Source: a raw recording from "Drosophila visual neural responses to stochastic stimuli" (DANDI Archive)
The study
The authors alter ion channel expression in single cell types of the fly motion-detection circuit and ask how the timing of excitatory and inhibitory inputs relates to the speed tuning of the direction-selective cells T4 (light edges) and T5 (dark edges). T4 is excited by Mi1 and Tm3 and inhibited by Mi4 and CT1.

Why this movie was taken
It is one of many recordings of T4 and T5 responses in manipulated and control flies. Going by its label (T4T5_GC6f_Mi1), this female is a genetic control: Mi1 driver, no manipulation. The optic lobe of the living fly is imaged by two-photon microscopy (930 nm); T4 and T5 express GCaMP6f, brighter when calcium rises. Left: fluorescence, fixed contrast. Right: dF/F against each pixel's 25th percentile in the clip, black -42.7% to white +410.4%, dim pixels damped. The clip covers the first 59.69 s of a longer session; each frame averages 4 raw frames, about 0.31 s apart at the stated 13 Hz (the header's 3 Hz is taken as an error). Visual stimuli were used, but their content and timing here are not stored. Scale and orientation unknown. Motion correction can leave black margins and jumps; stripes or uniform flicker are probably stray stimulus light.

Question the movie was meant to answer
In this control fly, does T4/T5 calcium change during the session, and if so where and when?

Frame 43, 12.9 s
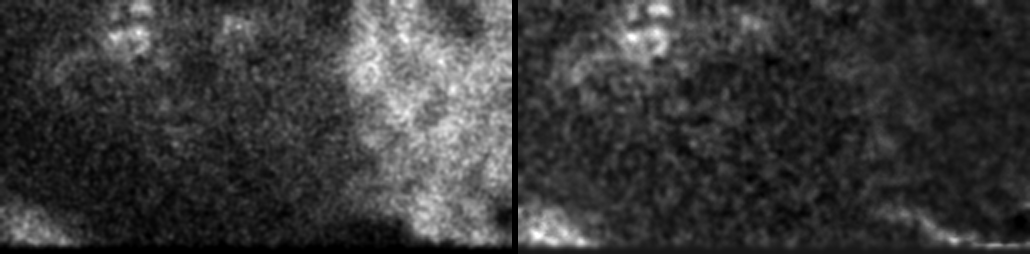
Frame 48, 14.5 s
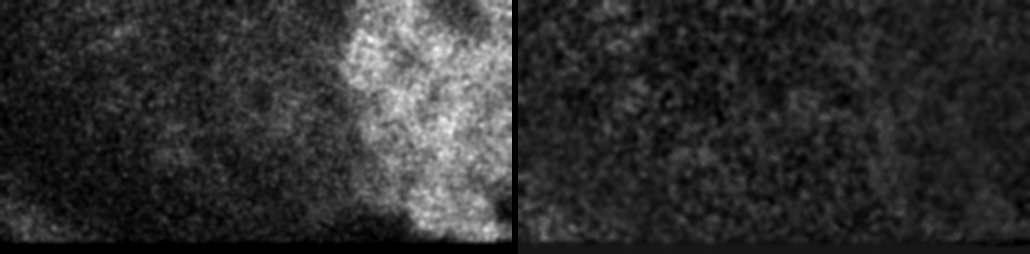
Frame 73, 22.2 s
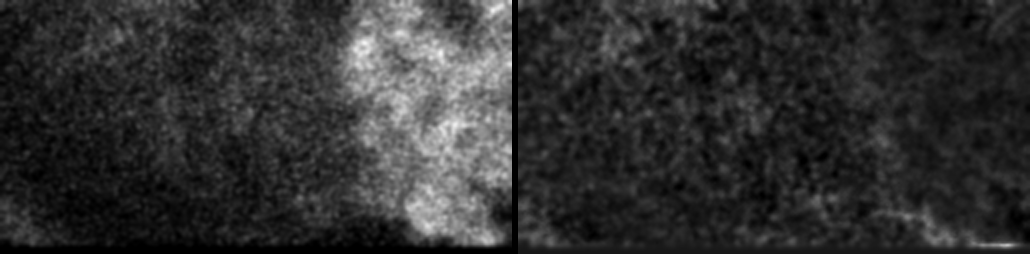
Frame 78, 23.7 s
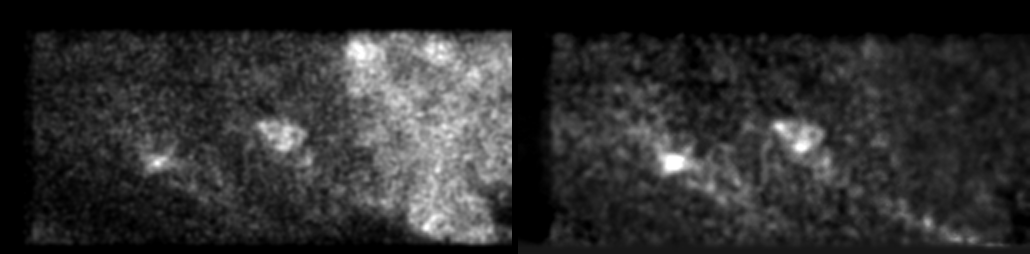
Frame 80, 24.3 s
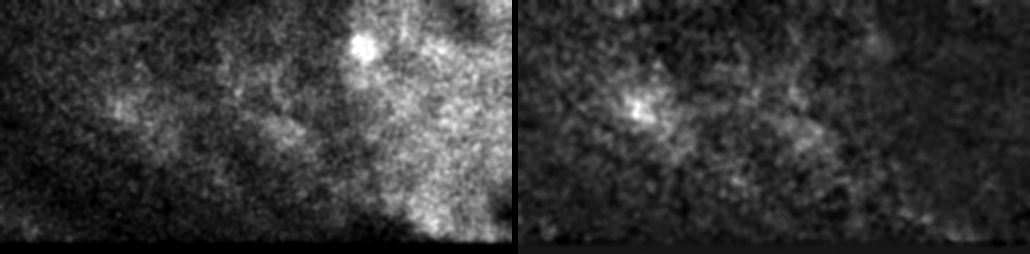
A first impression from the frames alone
The nearer path may also change strip with direction, giving four alternating strips like four lobula plate layers. Seen: the summary reported a shift of the farther path toward the bright mass in inward passages. Near the upper margin the nearer group also appears shifted the same way: it lies farther from the mass at 12.9 s (outward) than at 33.8 and 45.8-46.2 s (inward). Going toward the mass, the order would be outward, inward, outward, inward. Deeper in the field the nearer groups at 24.3 s (outward) and 47.7 s (inward) nearly overlap, so the evidence covers only part of the path. Known: T4/T5 terminals fill four lobula plate layers, with opposite preferred directions in adjacent layers, and their direction tuning is broad. Inference: an edge oblique to the layers' axes could drive one horizontal and one vertical layer together, and its reversal the other two. This would explain why both paths respond to the same edge and reverse together, which two opponent layers alone would not do.

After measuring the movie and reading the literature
Four fly motion strips, alternation unproven
The movie shows four parallel strips of motion-sensing nerve endings, as expected from the four known direction layers, and the two strips farther from the bright mass swap when the travelling activity reverses, but whether the two nearer strips swap too is inconsistent between passages.

T4 and T5 terminals fill four layers of the lobula plate, with opposite preferred directions in adjacent layers. The reader proposed that a travelling edge lights one strip of each pair, and its reversal the other two. The decisive tests, known edge directions and a layer marker, cannot be run because neither is stored.

Four strips are seen, at columns of about 65, 88, 113 and 142 near the top. The two farther from the bright mass switch with travel direction in 4 of 4 passages (index -0.39 and -0.48 outward, +0.26 and +0.65 inward), although one inward passage is not clean near the top. The far difference pattern repeats in 4 of 5 other flies (p<0.05); in the main movie the same strict test gave p 0.058.

The near pair is the actual claim, and it is mixed. At the top edge 3 of 4 passages fit; the second outward one does not. The 33.8 s frame probably contains a real edge response at the top, but deeper it is mixed with an event that starts at about frame 106. Over the whole path the four inward-minus-outward differences are all positive, but only one excludes zero, and it uses the mixed passage. The second outward and second inward passages cannot be told apart (+0.05 [-0.08,0.18]). Against my reading, one pairing of difference maps does repeat (0.51; 0.39 with row means removed); the other pairing is negative (-0.23), whereas the far pair is positive in both (0.73, 0.60). Among other flies, the near pattern repeats in 1 of 3, in the opposite order.

Other events separate the near strips more strongly (-0.73 and -0.53 against +0.45, +0.34 and +0.34), but strip lines came partly from those events: of three held-out events two fit and one does not (+0.05).

Could processing make this? Averaging four raw frames (0.31 s) can blend successive events, and peak maps do so further; it cannot create strips 25 px apart. The single plane and 60 s excerpt limit repeats. Frames moved back leave margins in 38, 39 and 78, and axial motion is not excluded.

The best account is canonical: a horizontal pair that switches, and a vertical pair recruited partly. Layer identity and mechanism are inferred. Layer maps and drive of two layers by diagonal motion are published (PMC5047565), as is diagonal tuning (PMC8769539); the source paper could not be read. Nothing new is established, and alternation of the near pair remains unproven.

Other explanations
(a) The reader's oblique edge: outward 1+3, inward 2+4. For: top edge 3 of 4; four of four differences positive; U1-D1 repeats in U2-D2. Against: U2 against D2 +0.05 [-0.08,0.18]; the other pairing is negative (-0.23); 2 of 3 other movies show no repeat and the third has the opposite order. ~0.2.
(b) Depth-dependent diagonal tuning. For: U1 is in strip 3 at the top and nearer strip 4 deeper. Against: not repeated in U2; PMC8769539 finds layers C/D uniformly tuned. ~0.1, may add to the above.
(c) U1/D1 and U2/D2 differ in edge type (for example light against dark), giving near patterns that depend on type. For: the near maps of U2 and D2 look alike. Against: edge types are not stored. Untested, may add to any of these.
(d) Motion or focus. Against: residual shifts <1 px in key frames. For: frames moved back by the processing; axial motion not excluded. ~0.05.

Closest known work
Nearest opened: PMC5047565. T4/T5 terminals imaged; cardinal gratings activate specific lobula plate sublayers, and diagonal motion activates parts of the regions of both component directions. Same: layered maps and one oblique motion driving two layers. Differs: gratings of known direction, not travelling edges of unknown direction.
PMC8769539 (passages read): ON/OFF edges with GCaMP6f; layers A/B hold diagonal classes, C/D are uniformly up/down. Explains partial co-recruitment. Differs: tuning per terminal.
PMC5582866 and PMC6361130 (abstracts only): four subtypes for four cardinal directions.
What is left as new: nothing established; at most, patchy recruitment of the near strips by a travelling edge.

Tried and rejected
Fixed near/far windows with centroid and argmax mixed strips 2 and 3; replaced by curved strip lines (14), straightened profiles (19), a bootstrap index (23) and tests with and without strip lines (28, 29). A global activity threshold for epoch timing found no epoch in the main movie, though epochs are plainly visible there, so it says nothing about that movie (28). Restricting D1 to frames 112-118 or 113-118 does not remove the overlapping event fully: strip 4 is still decaying until about frame 115 (29). My first report gave 0.8 and said all flies share epoch timing; both are corrected.

